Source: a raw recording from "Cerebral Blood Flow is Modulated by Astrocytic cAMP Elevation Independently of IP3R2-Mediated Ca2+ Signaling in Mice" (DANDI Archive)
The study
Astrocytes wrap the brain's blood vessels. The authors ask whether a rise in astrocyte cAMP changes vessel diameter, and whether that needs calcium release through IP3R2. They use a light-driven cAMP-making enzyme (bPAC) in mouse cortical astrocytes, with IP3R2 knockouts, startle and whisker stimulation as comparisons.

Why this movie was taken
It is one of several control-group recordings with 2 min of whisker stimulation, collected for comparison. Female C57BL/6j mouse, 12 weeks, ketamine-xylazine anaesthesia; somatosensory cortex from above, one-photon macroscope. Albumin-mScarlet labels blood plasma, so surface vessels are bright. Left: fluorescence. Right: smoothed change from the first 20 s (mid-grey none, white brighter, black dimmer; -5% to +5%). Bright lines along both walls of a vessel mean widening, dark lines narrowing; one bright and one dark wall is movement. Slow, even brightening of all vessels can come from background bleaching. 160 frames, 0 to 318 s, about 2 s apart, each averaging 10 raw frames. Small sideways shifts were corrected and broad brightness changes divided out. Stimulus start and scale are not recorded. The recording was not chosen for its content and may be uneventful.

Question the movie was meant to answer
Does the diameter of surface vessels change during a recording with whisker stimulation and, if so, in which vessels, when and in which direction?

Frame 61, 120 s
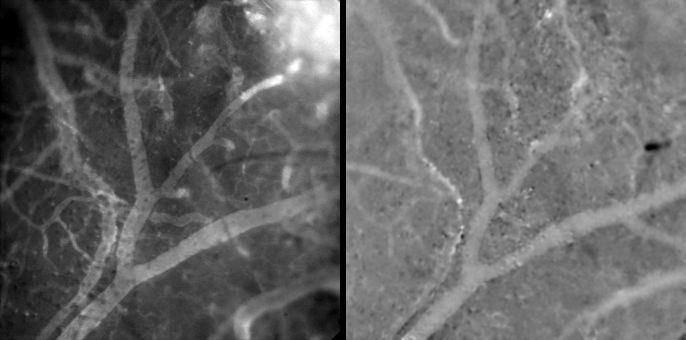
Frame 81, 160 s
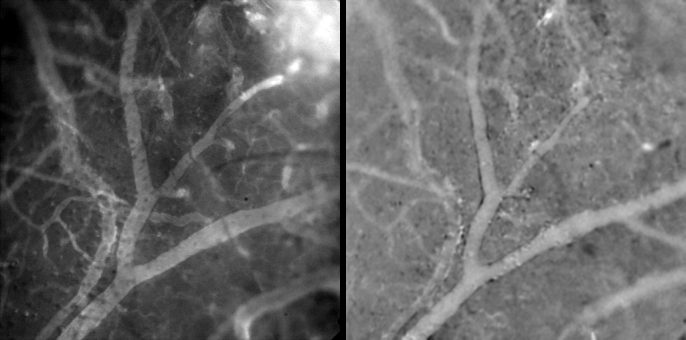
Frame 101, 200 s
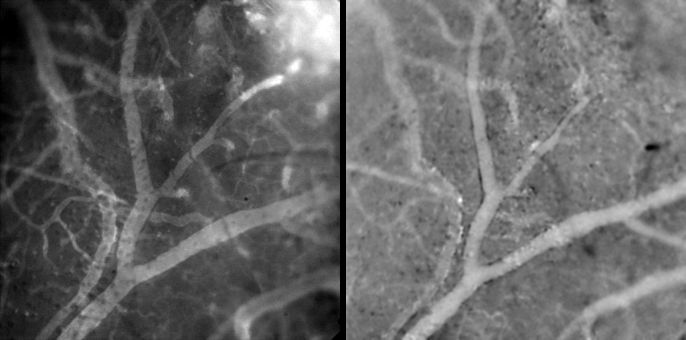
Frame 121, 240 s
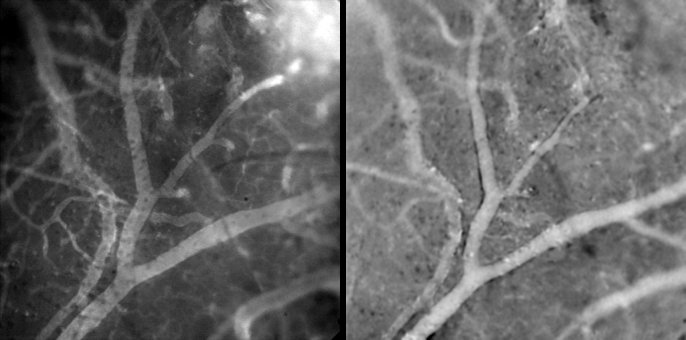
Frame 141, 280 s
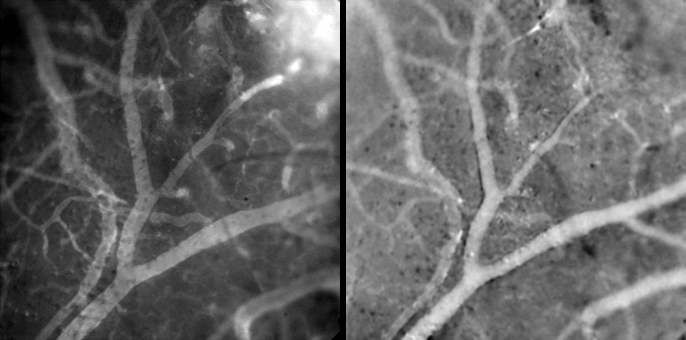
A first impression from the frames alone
A pial microvessel junction flips repeatedly between plasma-poor and plasma-rich filling, with long dwells and transitions of one or two frames. Seen: the same short segment is strongly dark at 108-144 s, bright at 160 s, dark at 162-172 s, bright at 180 s, dark at 190-208 s, bright at 218-226 s, briefly dark at 236 s, bright at 240-244 s, dark at 254-272 s, bright at 290-298 s and dark again at 308 s. The dark state returns in the same place with the same tail. Established: at small junctions red cells and plasma divide unevenly, and network models allow oscillation or several stable flow states. Inference: this may be an in vivo example of a junction with two preferred filling states, tipped by small pressure differences. A red-cell or leukocyte aggregate moving to and fro is the main alternative. The background does not predict it.

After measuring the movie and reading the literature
A tiny brain-surface vessel flickers between blood mixtures
In one anaesthetised mouse, one short stretch of a small brain-surface vessel near a vein held a steady middle brightness for about 100 seconds, then changed repeatedly between bright and dark, probably because the mix of plasma and red cells filling it changed, staying in each condition for 4 to 46 seconds at the main threshold.

What could not be tested comes first: flow direction, velocity, red cells and leukocytes were not imaged, raw frames were not available, and the source paper was not found. The cause below is therefore inference.

What is seen is one site in one of five albumin movies. Labelled plasma makes a segment brighter when it holds more plasma, although haemoglobin absorption and lumen width also matter. A short segment just above a large surface vessel is steady at an intermediate brightness for 96 s. At 98-106 s its right-hand arm dims and it turns dark. It then changes repeatedly between bright and dark: nine transitions at three threshold pairs, 5 to 17 across all those tried. Two preferred levels are supported after 104 s beyond all 300 surrogates, and not before. But 33 of 108 frames are intermediate, the dark level drifts, and one rise lasts about 30 s. 'Two states' is an approximation.

Averaging ten raw frames could produce intermediate levels from faster flicker and hides a small moving body. It cannot create changes lasting tens of seconds. Registration and brightness correction are unlikely causes: a neighbouring vessel stays within 0.3 px, sharpness is stable, and the change is confined to this vessel and a line leading to the large vessel. The brightness correction might explain weak negative correlations nearby.

My best reading is a changing mixture of plasma-rich and red-cell-rich inflows. Late bright levels exceed the early level by 13-15 while the distal right arm stays 5-12 below its own, so plasma probably arrives by another route. The large vessel's slow rise of 6.5-12 weakens this somewhat; small neighbours rose far less. The onset coincides with brightening of another vessel, but a larger regional change at 62-68 s had no such effect. An upstream obstruction fits equally abrupt steps. Bistability is allowed, not shown: arms show no lag and the diagonal arm barely opposes.

Long-dwell switching appears in 0 of 4 other albumin movies. Large jumps are not unique: rec_16130459 has a spiky site with 14 against 22 here. A faster two-peaked flicker occurs in a tributary in rec_16130457.

The nearest opened paper, PMC9270315, models self-sustained oscillation and cites earlier in vivo fluctuation; PMC6750893 describes fluctuating cortical bifurcations. What remains new is one filmed example with long dwells. Literature coverage was ten searches of open papers.

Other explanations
Probabilities overlap, because 1 and 2 could act through the mixing explanation.

1. Intrinsic bistability or self-sustained oscillation: about 12%. For: two preferred levels after 104 s beyond surrogates. Against: 33 of 108 intermediate frames, drifting dark level, slow rise at 258-286 s, threshold-dependent count (5-17), irregular dwells. The surrogate test rejects only a linear Gaussian process; it is also passed by the spiky site in rec_16130459, so it is not specific to bistability.

2. Upstream intermittent obstruction (leukocyte or red-cell aggregate, stall): about 20%. For: abrupt steps, dwells of seconds to tens of seconds. Against: nothing seen directly. Cannot be tested here.

3. A discrete body moving in and out of the segment: about 7%. For: sharp onset of a dark patch. Against: the patch also exceeds early brightness, the downstream line changes in phase, nothing is seen drifting. Raw-rate frames could still show one.

4. Narrowing or collapse of the small vessel: about 12%. For: the dark level nears background (107 against 106). Against: the downstream line changes too. Width cannot be measured when contrast is lost.

5. Motion, focus, bleaching or display artefact: under 2%.

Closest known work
Nearest opened: PMC9270315 (passages read): models in which a redundant vessel joining two branches gives self-sustained oscillation; it states that sustained oscillations have been observed in vivo (Kimura 1996) and in vitro (Forouzan 2012), neither of which I opened. Same: hematocrit redistribution at junctions. Differs: a model.

PMC6750893 (passages read): mouse cortical capillaries and simulation; velocities fluctuate at bifurcations as red cells alternate, and the authors say knowledge of temporal fluctuation remains limited. Same tissue; differs in scale and in using time-averaged analysis.

PMC11757897 (passages read): models with multiple equilibria; stochastic switching between equilibria is left as future work. No in vivo example in the passages read.

PMC10495839 (abstract only, a check, not opened): detection of capillary stalling in cortex, a possible upstream cause.
PMC7571285 (abstract only, checks, not opened): red-cell redistribution in artificial networks.

Left as new: one filmed cortical site with repeated, long-dwell changes of filling. Fluctuating microvascular filling itself is known.

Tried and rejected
Motion, focus, repeated frames (none that could cause it). Moving particle in kymographs and consecutive frames (none seen at 2 s). Lags (all zero, direction unresolved). Field-wide trigger (only the onset at about 100 s coincides with large regional change, and 62-68 s is larger without any switch). Threshold sensitivity (5 to 17 transitions). Phase-randomised surrogates (passed, but also passed by a spiky site, so not specific). Grid scan for two-peaked traces (passed by slow steps and bleaching curves, so not used). Slow brightening as the cause of the late bright level (small neighbours change far less, the large vessel nearly as much at the end).

